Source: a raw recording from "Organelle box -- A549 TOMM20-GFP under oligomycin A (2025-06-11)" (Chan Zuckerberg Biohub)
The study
Live, uninfected A549 human lung adenocarcinoma cells, GFP-tagged at endogenous TOMM20 (mitochondrial outer membrane), received DMSO vehicle or oligomycin A (0.5 or 5 µM), which blocks mitochondrial ATP synthase, 3 or 21 h before the first frame. They were imaged in 3D on a spinning-disk confocal.

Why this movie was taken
It is one of nine fields of well 02, given 0.5 µM oligomycin A; the set covers six conditions, one well each, and this field was not chosen for what it shows. Top left: TOMM20-GFP. Top right: brightfield, one plane. Bottom left: nuclear stain. Bottom right: merge, GFP green, nuclear stain magenta. There are only 3 frames, at 21, 22 and 23 h after treatment; no pre-treatment frame. Scale 0.349 µm per pixel. GFP is a maximum projection that may not span the cells' depth. Fluorescence is reduced in size, with fixed contrast and gamma 0.7; the brightest parts can saturate. Bleaching, drift and focus are uncorrected. Cells may move, divide or detach unseen between frames. Fields of one well may overlap and are not independent replicates.

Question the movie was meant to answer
None is stated; it can be used to ask what mitochondria, nuclei and cell shape look like under this treatment, and whether they change between frames.

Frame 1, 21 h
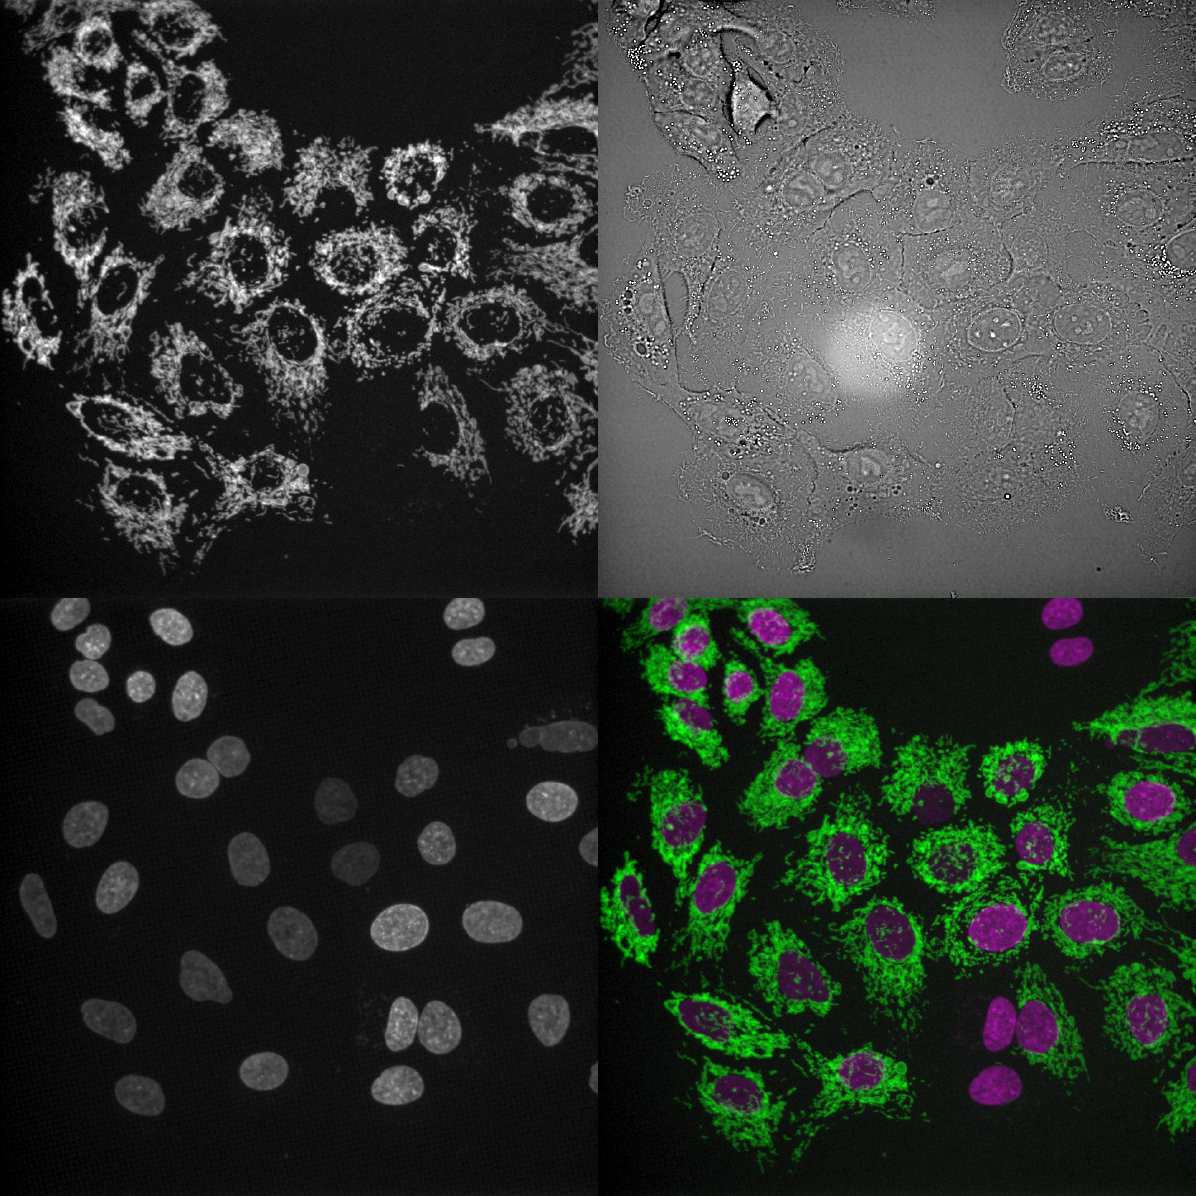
These A549 lung adenocarcinoma cells carry GFP on TOMM20, a protein-import receptor in the mitochondrial outer membrane, so the signal reports where mitochondria are and their shape, not their membrane potential or ATP output. Normally the respiratory chain pumps protons out of the matrix and ATP synthase lets them back in to make ATP, while fusion and fission keep remodelling the network. Oligomycin A blocks the synthase's proton channel. In other cells this slows respiration, tends to raise membrane potential and shifts ATP production to glycolysis; energy stress can also favour fission through AMPK and DRP1 (PMC11451547).

After 21 h of block, most cells remain spread and attached with smooth, oval nuclei, so the population is surviving, probably on glycolysis. Their mitochondria crowd around the nucleus and thin out toward the edge as short rods and dots, with longer tubules in some cells. A vehicle field at the same time has mitochondria of similar shape and reach, so no clear drug effect on the network is visible here. One small cell holds several swollen, ring-like mitochondria; its neighbour just below has one round body, and a lower central cell has a TOMM20-lined sphere nearly 4 µm wide, suggesting local stress in a few cells. Several intact nuclei, including an isolated pair at the upper edge, have little or no TOMM20-GFP around them although brightfield shows spread cells there, so these cells probably express little or none of the tag. Small bodies beside one elongated nucleus may be micronuclei.

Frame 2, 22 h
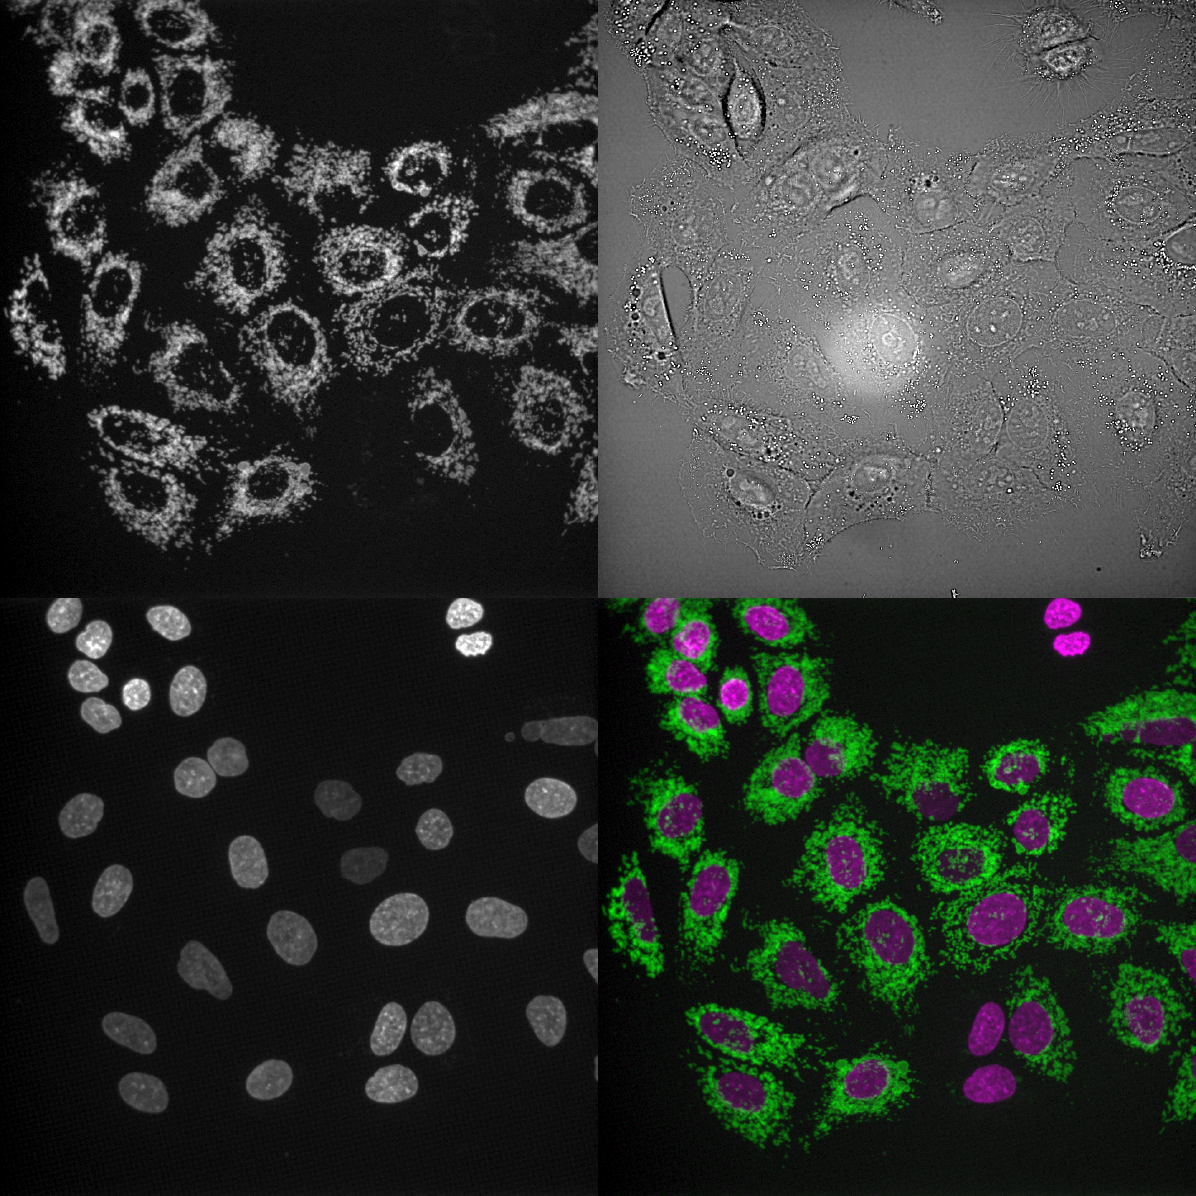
Across most cells, mitochondria have become shorter and more separate: many peripheral rods and tubules seen at 21 h are now dots or stubby rods, and the outer limit of TOMM20-GFP draws in from about 12 to 10 µm from the nucleus. This fits fission outpacing fusion, with some withdrawal toward the nucleus. The image keeps its fine detail, so defocus is an unlikely explanation. Energy stress could drive the shift, but vehicle-treated cells in other wells lose mitochondrial reach by about as much in their first imaged hour, so oligomycin is not required. Repeated imaging is a plausible shared cause, because light on fluorescent molecules generates reactive oxygen that can damage mitochondria (PMC11567556). The ring-bearing cell keeps its swollen mitochondria, its neighbour just below now has more round, isolated ones, and the lower central cell has spheres on both sides of its nucleus.

The two nuclei at the upper edge shrank, brightened and became lumpy as their surrounding cytoplasm retracted, leaving fine fibres; the lower one lost about 30% of its area. Their chromatin is condensing, from either early apoptosis or mitotic entry. The small cell in the crowded corner has a nucleus nearly twice as bright but no smaller, and several neighbours brightened too, so dye uptake may be rising there before any compaction. Other nuclei remain smooth and intact at almost unchanged size, so most cells are still surviving.

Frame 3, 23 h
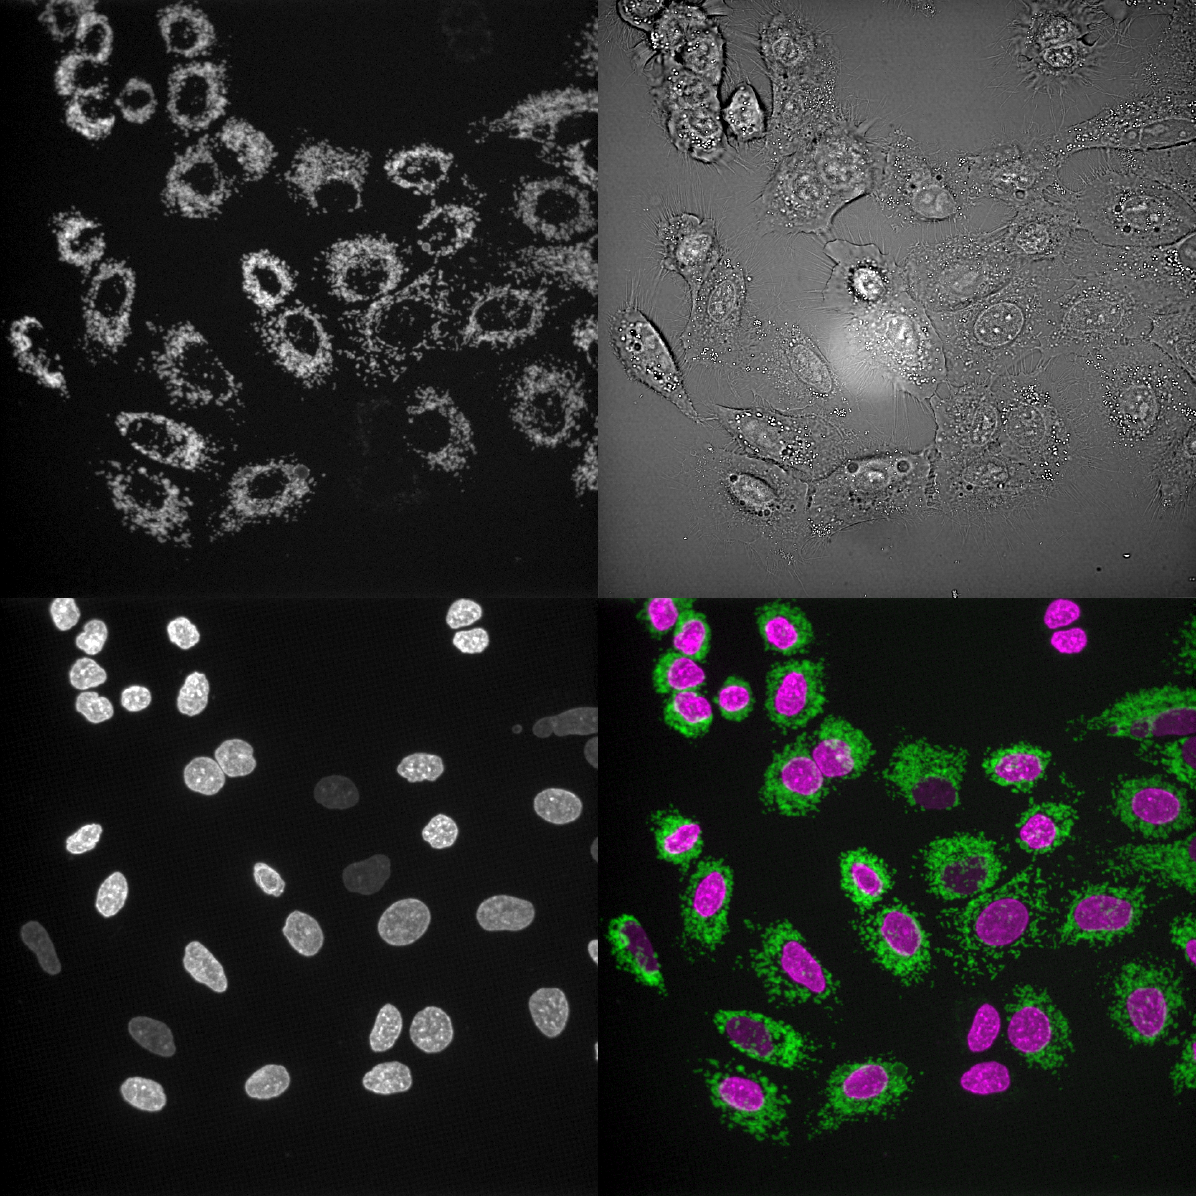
Retraction and nuclear compaction have spread from a few cells to much of the population: about half of the nuclei have now lost more than a fifth of their 21 h area. The upper-left cluster has rounded up, its TOMM20-GFP drawn into tight perinuclear rings, and a central cell has collapsed from broad and flat to small, its bright nucleus less than half its former area. A cell at the left has done the same, trailing fine retraction fibres. Loss of adhesion and actomyosin contraction probably carry the mitochondria inward, so their crowding need not mean more fission. Cells on the right are still mostly spread.

The two upper-edge nuclei remain separate and compact, with nucleoli still visible, and shrank no further, so mitotic entry now looks unlikely; early apoptosis or reversible stress fits better. No nucleus has fragmented. Many nuclei are brighter, some with little shrinkage, so continued dye uptake may add to condensation. A few nuclei stay dim and smooth, but two of the four dimmest have narrowed by over a fifth, and others almost as dim at 21 h are now bright and shrunken, so low dye at the start did not protect. A vehicle field in its third frame shows equal or stronger rounding and nuclear compaction, so oligomycin is not needed for this response; light or dye toxicity or handling may contribute, and an added drug effect remains possible.

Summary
ATP synthase normally uses the respiratory proton gradient to make ATP; oligomycin A blocks it, and many cells then rely on glycolysis. TOMM20-GFP reports outer-membrane position and shape, not ATP or membrane potential. At 21 h most of these A549 cells were spread, with smooth nuclei and perinuclear mitochondria that extended outward as rods and some tubules, much as in a vehicle field. A few cells already had swollen, ring-like mitochondria or TOMM20-lined spheres. By 22 h the mitochondria in most cells were shorter and more separate, which fits fission outpacing fusion. Two upper-edge cells with little or no TOMM20-GFP retracted onto fine fibres, and their nuclei shrank and brightened. By 23 h retraction had reached the upper-left cluster, a cell at the left and a central cell, packing their mitochondria around compact nuclei. Most cells on the right stayed spread. No nucleus fragmented and no division was seen. The cells were probably stressed and perhaps dying, but death was not shown.

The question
The movie answers it partly. All three frames show mitochondria, nuclei and cell shape under 0.5 µM oligomycin, and all three change: mitochondria shorten and draw inward over both hours (outer limit about 12, 10 and 9 µm from the nucleus), while retraction and nuclear compaction begin in a few cells at 22 h and spread by 23 h. These changes do not require oligomycin. Over two hours the typical nucleus lost 19% of its area and became 2.3 times brighter here; in a vehicle field first imaged at 3 h it lost 26% and became 3.2 times brighter, with widespread rounding, while in a vehicle field first imaged at 21 h it lost only 5%. A shared cause such as light or dye toxicity or handling is therefore likely. A second 0.5 µM and a 5 µM field at 21 h changed more than their vehicle match, so the drug may add to it, but one or two fields per well cannot separate this from differences between wells. Retraction in cells with little or no TOMM20-GFP argues that bright GFP expression is not required. Wells imaged only once at 23 h, and unstained wells, would help separate these causes.

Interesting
1. A dim nucleus at 21 h does not predict escape from compaction. Four nuclei stay dim to 23 h, but two of them lose over a fifth of their area; five others among the nine dimmest at 21 h brighten strongly and shrink by a quarter to more than half. Brightening and shrinkage go together, so condensation, dye entry or both may brighten stressed nuclei; dye export, known in an A549-derived line (PMC3756282), could keep a few dim. Confidence is moderate that starting dye level does not predict the outcome here, low for the cause. Vary dye and light dose, add an efflux inhibitor, and include a death marker.

2. Mitochondria shorten before most cells retract: by 22 h they are shorter across the field, yet only one of 29 tracked nuclei has lost more than a fifth of its area. The large cell right of centre, whose mitochondria are short rods and dots throughout, keeps a broad shape and smooth nucleus to 23 h. Fragmentation therefore probably does not require retraction, and need not lead quickly to collapse. Confidence is moderate. Image a matrix marker in 3D at short intervals, with and without DRP1 knockdown.

3. Large, dark-rimmed bodies become prominent by 23 h in the lower central cell and the ring-bearing cell, and these coincide with TOMM20-lined spheres, some already present at 21 h. They are probably grossly swollen mitochondria, or droplets or vacuoles tightly wrapped by mitochondria. Similar bodies in a cell at the right have no clear TOMM20 rim, and the left-edge and lower-left cells held small dark droplets from the start, so some may be lipid or endosomes. Confidence is moderate for the coincidence, low on identity, because brightfield is one plane. Stain for a matrix marker, neutral lipid and LAMP1.

